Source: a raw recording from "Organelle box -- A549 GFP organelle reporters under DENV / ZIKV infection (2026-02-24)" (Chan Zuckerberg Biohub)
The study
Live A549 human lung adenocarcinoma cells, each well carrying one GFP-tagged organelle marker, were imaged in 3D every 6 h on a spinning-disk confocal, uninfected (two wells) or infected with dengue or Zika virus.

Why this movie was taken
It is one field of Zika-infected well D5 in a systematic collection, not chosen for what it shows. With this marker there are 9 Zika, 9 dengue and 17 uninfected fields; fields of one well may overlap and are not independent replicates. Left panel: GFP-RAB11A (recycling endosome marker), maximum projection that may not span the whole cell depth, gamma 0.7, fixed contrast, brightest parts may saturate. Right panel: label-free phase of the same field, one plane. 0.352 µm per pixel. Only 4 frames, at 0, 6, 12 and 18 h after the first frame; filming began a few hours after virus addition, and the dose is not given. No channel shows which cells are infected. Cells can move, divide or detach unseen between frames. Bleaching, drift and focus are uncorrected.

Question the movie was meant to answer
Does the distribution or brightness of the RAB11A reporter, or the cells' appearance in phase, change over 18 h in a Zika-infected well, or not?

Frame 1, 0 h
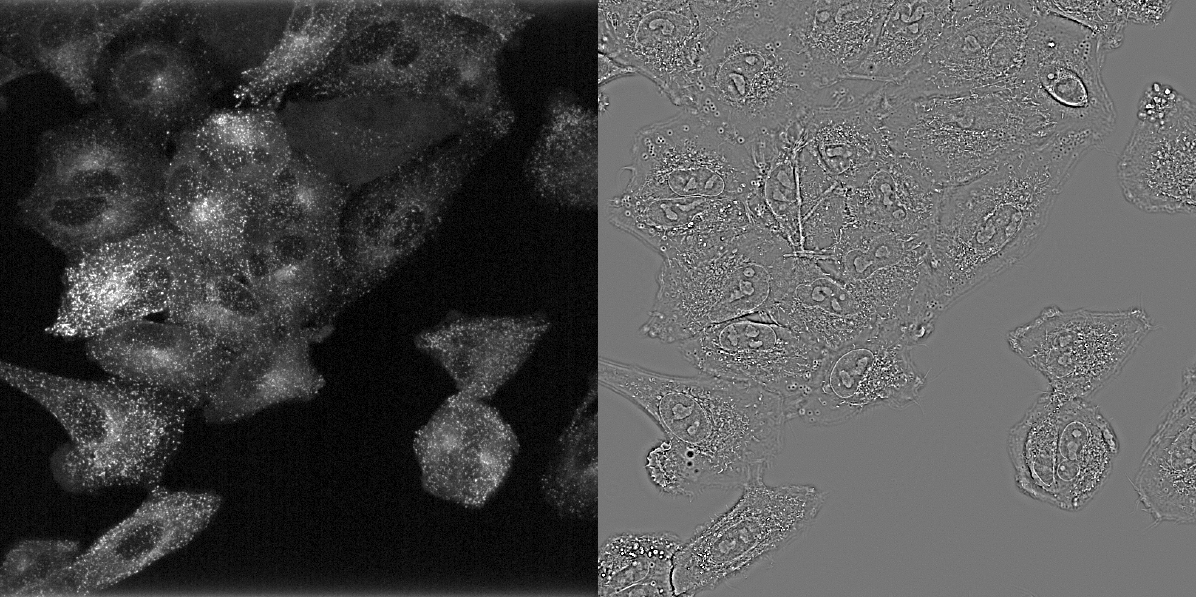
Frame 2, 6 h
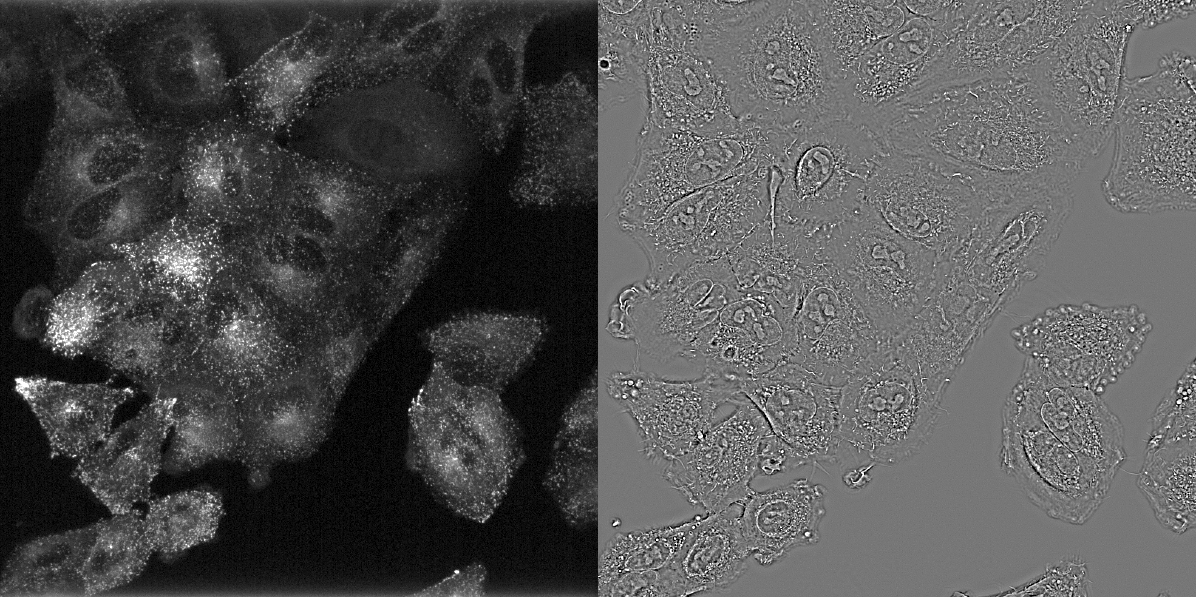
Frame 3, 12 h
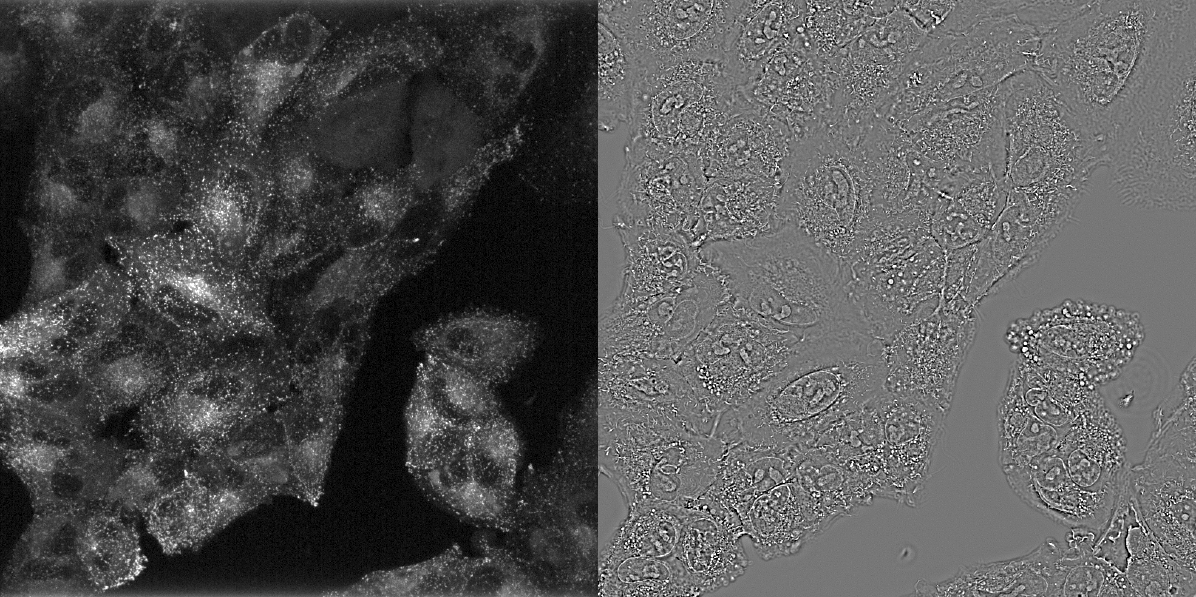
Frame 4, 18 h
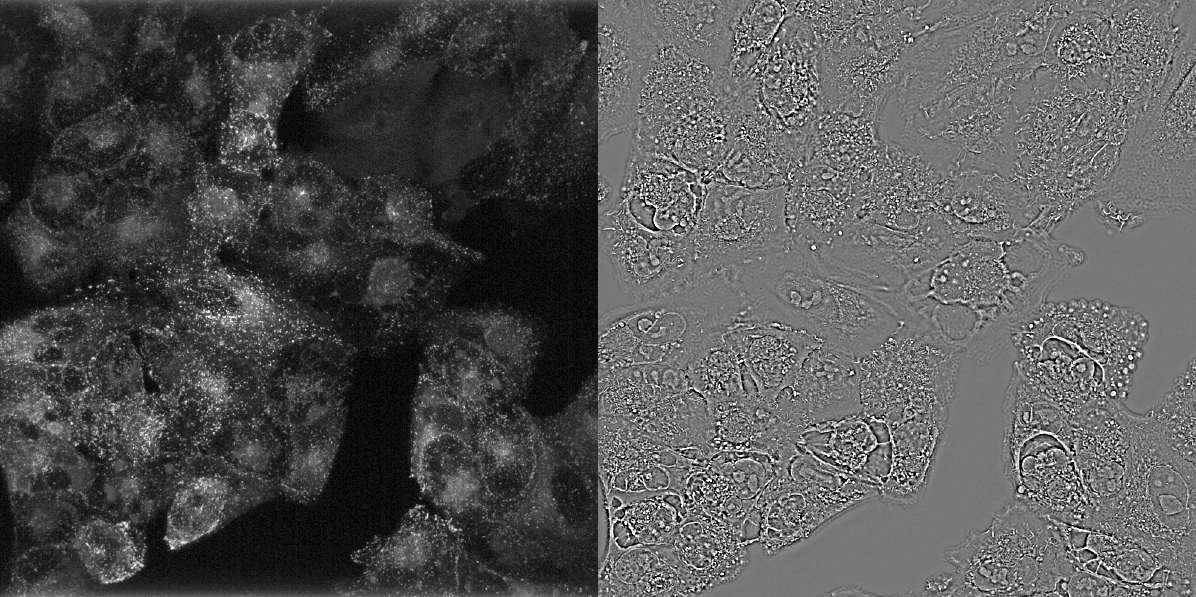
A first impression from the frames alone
Granular cell bodies sit beside clear chambers across the field at 18 h, while RAB11A stays punctate. Frames: between 12 and 18 h, thick curved contours and clear chambers appear at several separate places, with rounded granular bodies beside them. RAB11A puncta persist, and several chambers hold little reporter. Earlier notes: two other fields of this Zika well look the same and three uninfected fields do not. Inference: cells may be losing adhesion or forming vacuoles before the recycling compartment is visibly disrupted. Candidate causes are ER-derived or macropinocytic vacuoles, fluid trapped between contracting neighbours, or thin lamellae overlapping. There is only one Zika well, so a well effect is not excluded.

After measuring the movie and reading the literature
Large clear chambers appear in Zika-infected cells
By the last time point, some human lung cells in one Zika-exposed well had shrunk into grainy lumps next to large clear chambers while their recycling-compartment dots remained; this resembles giant vacuoles already described for Zika, but the film cannot show whether the chambers lie inside or between cells, or that the virus caused them.

What cannot be tested comes first. No channel marks infection, membranes, ER or fluid, and all Zika fields share one well. Cause and origin below are inference.

The observation holds. At 18 h about eight sites in this field show a compact granular body beside smooth chambers with thick bright walls, some divided by septa. The largest are about 10 µm across. In shuffled tiles scored before decoding, large chambers were in six of nine tiles here and four of nine in ZIKV_3, but none of nine in ZIKV_8, which had three tiles with small rimmed vacuoles. One dengue and two uninfected fields had none in 27 tiles. At 12 h only one of 54 tiles had one, at a cell junction of this field. Blinding was imperfect because I had viewed the fields. A ridge count agreed only in part; a dark-patch measure failed.

RAB11A stays punctate. Of 14 granular bodies, none had fewer spots than the 10th percentile of comparison discs. In this field five of seven were below the comparison median and two near the 10th percentile; in ZIKV_3 none of seven was below the median. Bright GFP fell 17% here, the largest fall of six fields, but 14% in ZIKV_8 and 11% in one uninfected field.

What are the chambers? One free-margin cell is ringed by rounded chambers, with thin lamella and puncta outside them and no neighbour at its outer edge, favouring vacuoles in its own periphery. Yet GFP in those chambers is no higher than in the brightest cell-free disc, other chambers are angular along cell borders, and the one at 12 h lies at a junction. I put mainly intracellular vacuoles at 45%, extracellular spaces or torn lamellae at 40-45%, cell-in-cell at 5-10%. Vacuole origin, and the proposed order of events, remain untested.

Could the imaging make this? Phase is one plane and got sharper by 18 h, so a plane shift could expose existing chambers, though ZIKV_8 sharpened too without them. The GFP projection can hide or fill chambers. Six-hour sampling can exaggerate sudden onset.

The record reports no phenotype. Zika vacuolization with paraptosis-like death is known: the nearest work opened is a review, with further cases in neural progenitors and myoblasts; the original was not readable. Infected A549 lose impedance with rounding from about 24 h. What may be new is only the pairing with retained live RAB11A puncta. This is probably a further case of a known cytopathic effect. Fluid dextran, membrane or ER-lumen markers and viral antigen across several wells would decide.

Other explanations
1. Extracellular fluid spaces between contracting neighbours, or holes in a retracting lamella: about 40-45%, nearly as likely as vacuoles, probably true for some. For: angular chambers along borders; a nearly GFP-empty notch and free-margin chambers near background; the only large chamber at 12 h sits at a junction; Zika-infected A549 lose impedance with rounding from about 24 h after infection. Against: the free-margin cell's chambers are enclosed by peripheral lamella.
2. Cell-in-cell (entosis): 5-10%, for the cup-shaped spaces in the detached group. Against: septate and angular chambers elsewhere.
3. Origin of any intracellular vacuoles: ER favoured by literature only; macropinocytic possible, as A549 forms such vacuoles under a drug. Not testable here.
4. Imaging: under 5% as sole cause. Phase is one plane, and its sharpness index rose 22.9 to 26.3 between 12 and 18 h, so a plane shift could expose chambers already present at other depths. It rose in ZIKV_8 too, without large chambers. The GFP projection cannot create phase chambers, but it can fill or hide them in GFP and so blocks an inside/outside verdict. Six-hour sampling can make onset look sudden.
5. Well, density or handling effect without virus: about 20-25%. Denser uninfected and dengue fields lack chambers, but there is one Zika well.

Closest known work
Nearest opened: PMC6971992, a review of Monel et al. 2017: ER-derived vacuoles seen by time-lapse and electron microscopy in Zika-infected cells, ending in paraptosis-like death. Same: virus, large vacuoles. Differs: vacuole origin was determined; no RAB11A imaging in A549 in the passages read.
Nearest in cell type, opened: PMC9431523: Zika-infected A549, impedance decline from about 24 h with rounding, detachment by about 60 h; no vacuole account in the passages read.
PMC9555206 (opened): vacuoles in infected neural progenitors, seen at 9-16 h and more numerous at 72 h; cites vacuolization in HeLa, fibroblasts and astrocytes. PMC7508361 (opened): paraptosis-like vacuolization in infected myoblasts at 48 h. PMC9267113 (opened): macropinocytic vacuoles in A549 under a drug, no virus.
PMC5470047 (Monel et al., EMBO J): not readable.
Left as new: only the pairing of such chambers with retained live RAB11A puncta in A549; searching was limited.

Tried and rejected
Dark-patch area did not separate conditions: uninfected fields at 0 h scored as high or higher. Long-ridge count is only partly specific; it fires on rounded and dying cells and was already raised in ZIKV_3 at 6 and 12 h. GFP depth in chambers as an inside/outside test is inconclusive. RAB11A loss in affected bodies: not found. 'Two other Zika fields look the same' holds for ZIKV_3 but not ZIKV_8; the first reader may have meant other fields.

